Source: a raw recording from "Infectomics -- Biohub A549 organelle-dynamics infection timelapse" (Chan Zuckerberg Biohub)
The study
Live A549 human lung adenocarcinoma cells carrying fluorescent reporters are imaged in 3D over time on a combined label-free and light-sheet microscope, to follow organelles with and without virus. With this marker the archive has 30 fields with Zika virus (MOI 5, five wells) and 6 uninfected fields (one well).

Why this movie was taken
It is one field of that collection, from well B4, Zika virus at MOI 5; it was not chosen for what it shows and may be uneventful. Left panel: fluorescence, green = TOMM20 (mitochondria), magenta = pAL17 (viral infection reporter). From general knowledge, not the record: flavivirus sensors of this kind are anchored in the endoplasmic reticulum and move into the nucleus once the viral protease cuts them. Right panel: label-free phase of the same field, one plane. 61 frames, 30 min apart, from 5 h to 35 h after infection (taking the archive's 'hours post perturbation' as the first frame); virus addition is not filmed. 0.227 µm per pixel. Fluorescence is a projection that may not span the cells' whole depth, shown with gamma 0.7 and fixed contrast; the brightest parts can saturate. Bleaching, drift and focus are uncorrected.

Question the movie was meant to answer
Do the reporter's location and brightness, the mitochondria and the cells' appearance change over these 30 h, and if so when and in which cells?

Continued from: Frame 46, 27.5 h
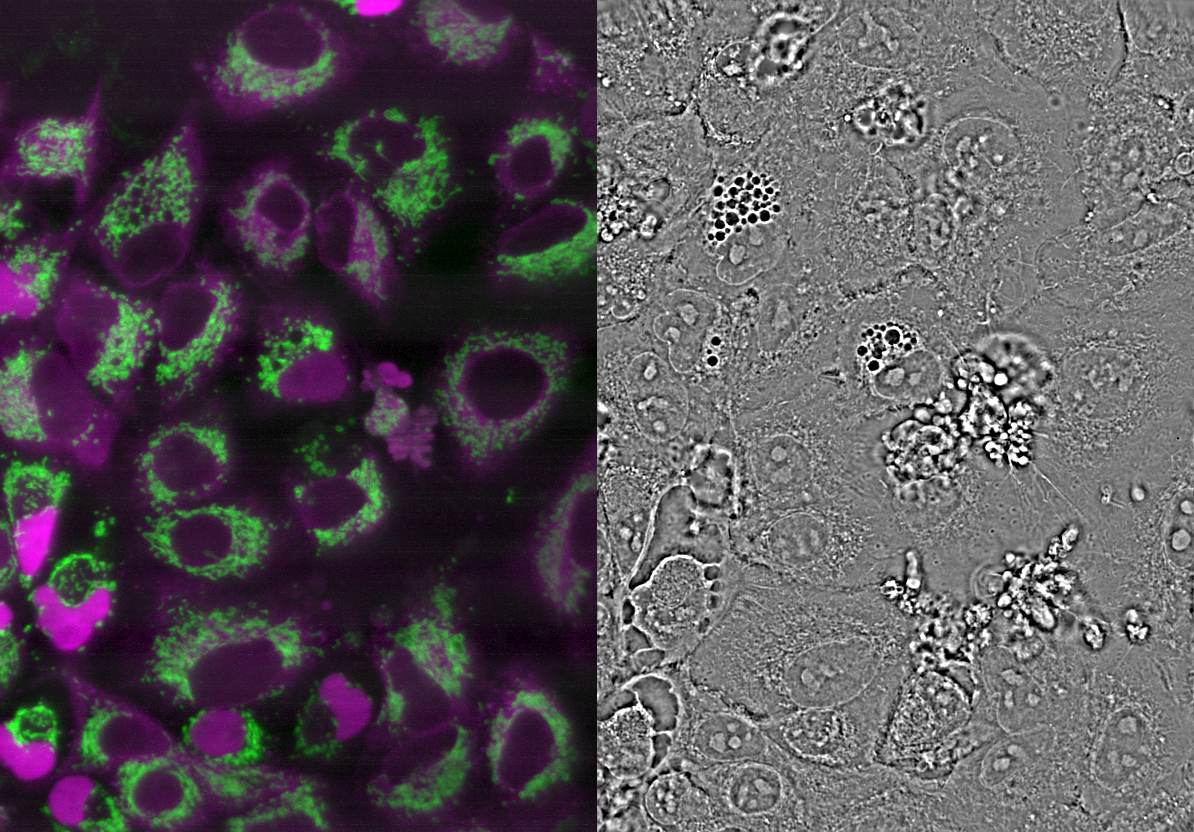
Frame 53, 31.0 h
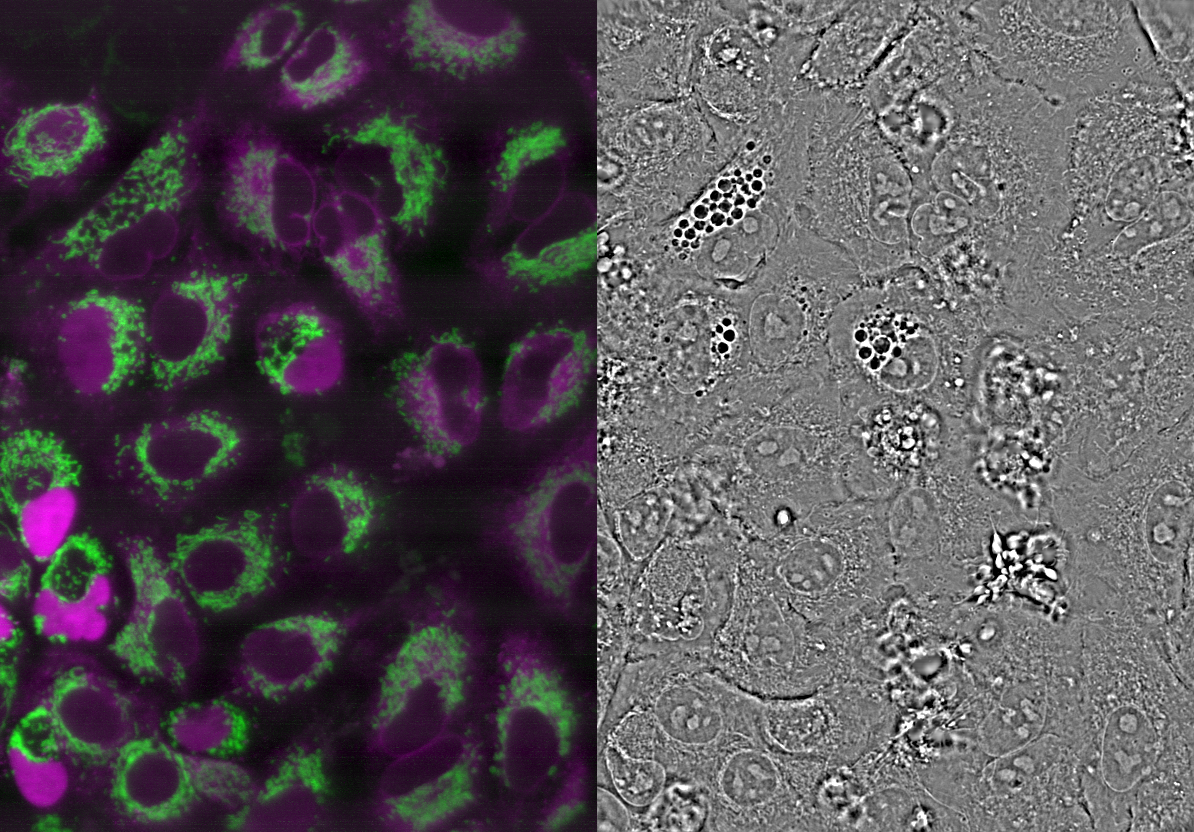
Reporter-bright cells keep dying while dim ones keep dividing. The bright cell near the bottom centre, the lower daughter of the 18.5 h division, condenses into a compact reporter body by 28.5 h and is gone by 30.0 h. A bottom-left cell fragments by 29.0 h. Two left-edge cells are lost between 28.0 and 30.0 h, leaving blebbed material: one has a reporter-filled nucleus, the other a dim nucleus with reporter gathered in its cytoplasm. The condensation and fragmentation suggest apoptosis. Meanwhile the large dim cell in the lower half rounds at 28.5 h and divides by 29.0 h, and dim cells right of centre and at the top divide by 30.0 and 30.5 h. These cells are probably uninfected or earlier in infection.

A new cell at the upper left fills its nucleus with reporter from 28.5 h and holds it, while its few dark vacuoles become a cluster. The vacuolated cell above centre stays bright, but the most vacuolated cell stays dim, so vacuolation is at best loosely tied to protease activity.

The brightest lower-left cells survive, and their clear moats close as the layer respreads, so bright reporter does not set the time of death.

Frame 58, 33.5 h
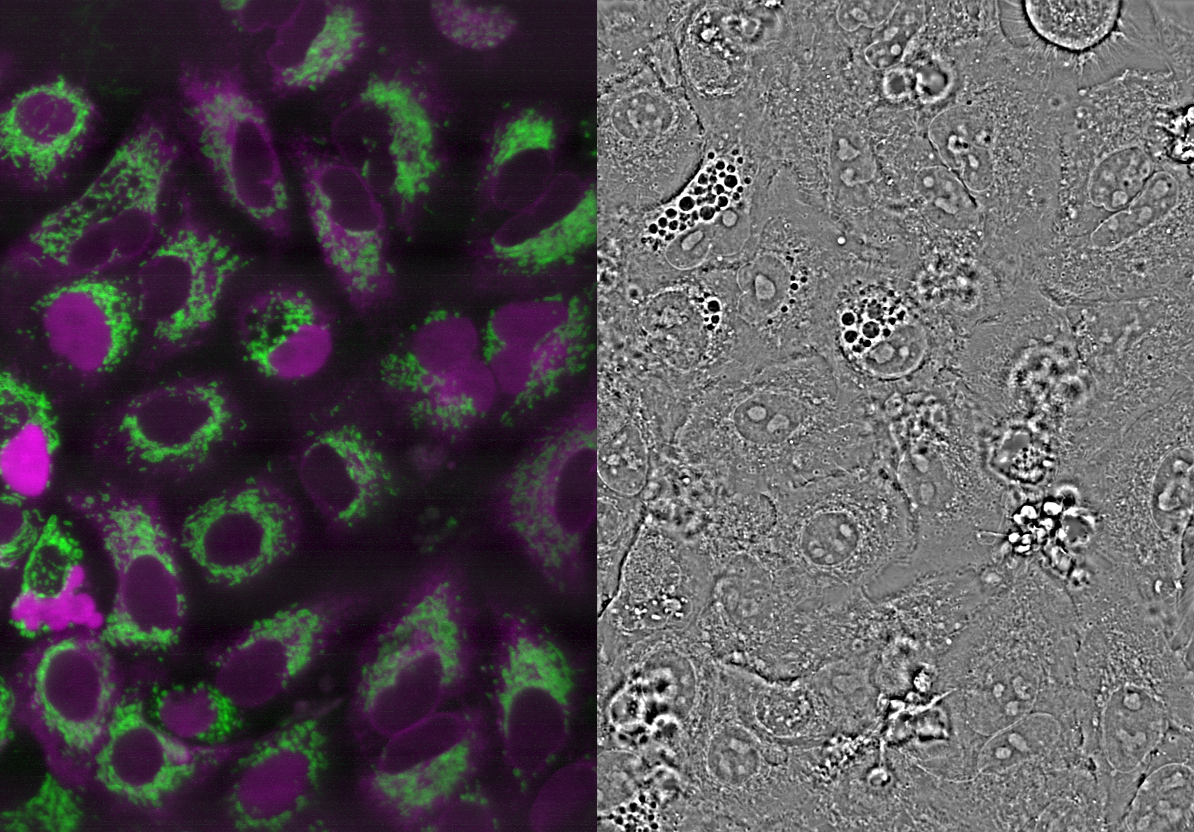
Two adjacent cells right of centre switch to nuclear reporter, so the presumed protease signal is still recruiting new cells at 32 h. They are the two daughters of the dim cell that divided there by 30.0 h. Both have re-formed, dim, outlined nuclei at 31.0 h, then fill together from 31.5-32.0 h to two or three times that level by 33.0 h. Daughters of other dim cells that divided at 27.0 and 29.0 h stayed dim for hours, so ordinary nuclear re-import is a poor explanation; sisters inheriting one infection fits better. The left cell's mitochondria become shorter and more scattered as it fills, a closer coupling than in the first brightening cells.

Late death also reaches the very bright group: the cell in the lower-left corner keeps its nucleus and tight mitochondrial ring through 32.5 h, then by 33.0 h has lost its nuclear signal, with blebbed material in its place. Abrupt loss suggests membrane rupture or detachment. Its lobed-nucleus neighbour survives, its nucleus still large and bright.

At the top edge, a dim cell rounds by 33.5 h with retraction fibres, probably entering mitosis. Most other dim cells keep threadlike networks.

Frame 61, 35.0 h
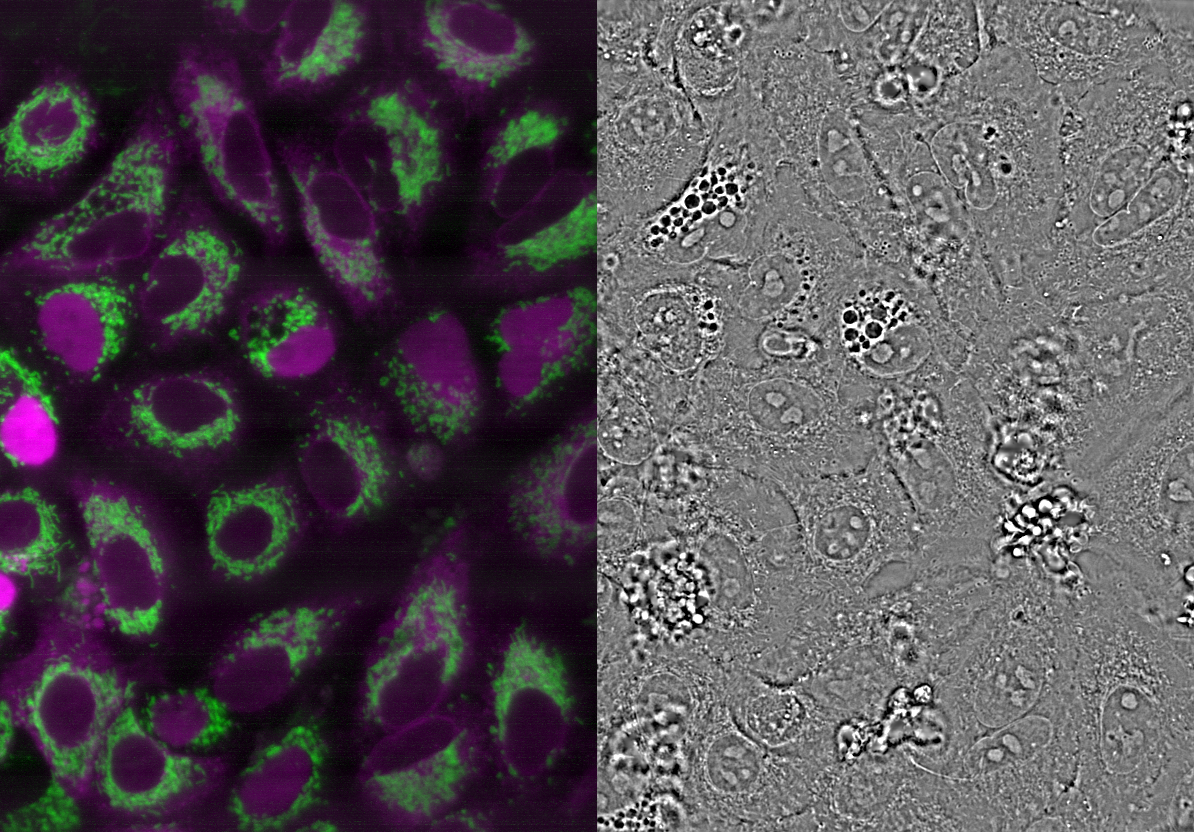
The very bright lobed-nucleus cell at the lower left finally dies. It keeps a mitochondrial network and a large nucleus at 34.0 h, but by 34.5 h it has shrunk to a sharp-edged body with faint TOMM20 specks and one compact reporter mass, about a quarter of the nucleus's earlier area; by 35.0 h only dim puncta and a blebbed remnant remain. Nuclear condensation followed by abrupt loss suggests apoptosis ending in membrane rupture. Its neighbour at the left edge survives with a compact, very bright nucleus.

The other reporter-filled cells persist, including the sister pair right of centre, whose nuclei hold or still gain signal and whose left member keeps short, scattered mitochondria. The rounded top-edge cell has flattened around a dim nucleus by 34.0 h, probably one daughter, with any sibling outside the field. Most dim cells retain threadlike networks.

Over the movie, sustained nuclear gain often precedes death by 12 h or more, but its brightness does not set the delay, and some dim cells die too. Uninfected fields show neither sustained nuclear filling to this brightness nor a build-up of remnants, so viral protease is the likely driver of the gain, though no viral stain confirms it cell by cell.

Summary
A549 cells carry a reporter that is presumably anchored in the ER until viral protease frees a fragment able to enter the nucleus. TOMM20 follows the mitochondria. At 5 h the layer was spread, with threadlike mitochondria and some reporter already in most nuclei, as in uninfected fields. From 7 to 12 h many cells divided, which temporarily redistributed reporter and packed mitochondria into rings. From about 12 h a subset of nuclei brightened while neighbours dimmed. The first deaths, at 19.5-20 h, struck cells without strong nuclear reporter, one with swollen mitochondria. From 21 h some bright cells contracted or had indented nuclei, and from 24 h they began to die, alongside some dim cells, with most losses between 26.5 and 30 h and later ones at 33 and 34.5-35 h. Condensed reporter bodies and blebbing suggest apoptosis in several. New nuclei began to fill at about 24.5, 28.5 and 32 h, consistent with slower or later infection. Many dim cells kept threadlike networks, and some divided as late as 30.5 h.

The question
Largely answered for the reporter and for death. Nuclear reporter rises in a subset: right of centre, left of centre and in the lower half from 12-13.5 h, with very bright lower-left nuclei by 15.5 h and later recruits. The frames at 8.5, 15.5, 25.5 and 35 h show this contrast. Uninfected fields, all from one well, keep at most a few nuclei this bright after 18 h, and no nucleus followed there showed a comparable rise; two other infected wells do keep such nuclei. Refractile remnants build up from about 21 h here and in those infected wells, but not in three uninfected fields. Mitochondria change less consistently: many bright cells keep extended networks until shortly before death, while early swelling occurred in a cell that never brightened strongly. Nuclear gain precedes death by about 12-22 h, but some bright cells survive, and dim cells die, including a lower-right cell whose nuclear reporter had faded for hours. Which single cells are infected needs viral staining.

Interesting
1. *Vacuoles without reporter gain.* One upper-left cell, a daughter of the 10 h division, accumulates dark vacuoles from about 14.5 h yet stays dim and alive at 35 h; another, a daughter of the 8.5 h division, has vacuoles by 23 h and fills its nucleus mostly after 25.5 h. Zika is known to cause ER-derived vacuoles in other cells [PMC6971992], but endosomes, macropinosomes or stress could also explain these. Such dense clusters were not found in three uninfected fields. The uncoupling is fairly clear, the cause uncertain. Test with ER and endolysosomal markers, dextran uptake, and NS3 or dsRNA staining.

2. *Sisters that fill together.* A dim cell right of centre divides by 30 h, and both daughters fill their nuclei from about 32 h, while daughters of other dim cells stay dim. This suggests one infection shared at mitosis. Confidence is moderate; test with lineage tracking and viral RNA imaging.

3. *Division of a reporter-bright cell.* It rounded by 17.0 h and divided by 18.5 h; both daughters refilled their nuclei and both died, one by 26.5 h and the other between 28.5 and 30 h. An established infection signal therefore does not block mitosis or save the daughters. Confidence is fairly high for the lineage; test across many bright divisions.

The fading of the starting nuclear signal and puncta in dim cells happens equally in uninfected fields, so it is turnover, bleaching or dilution rather than infection.

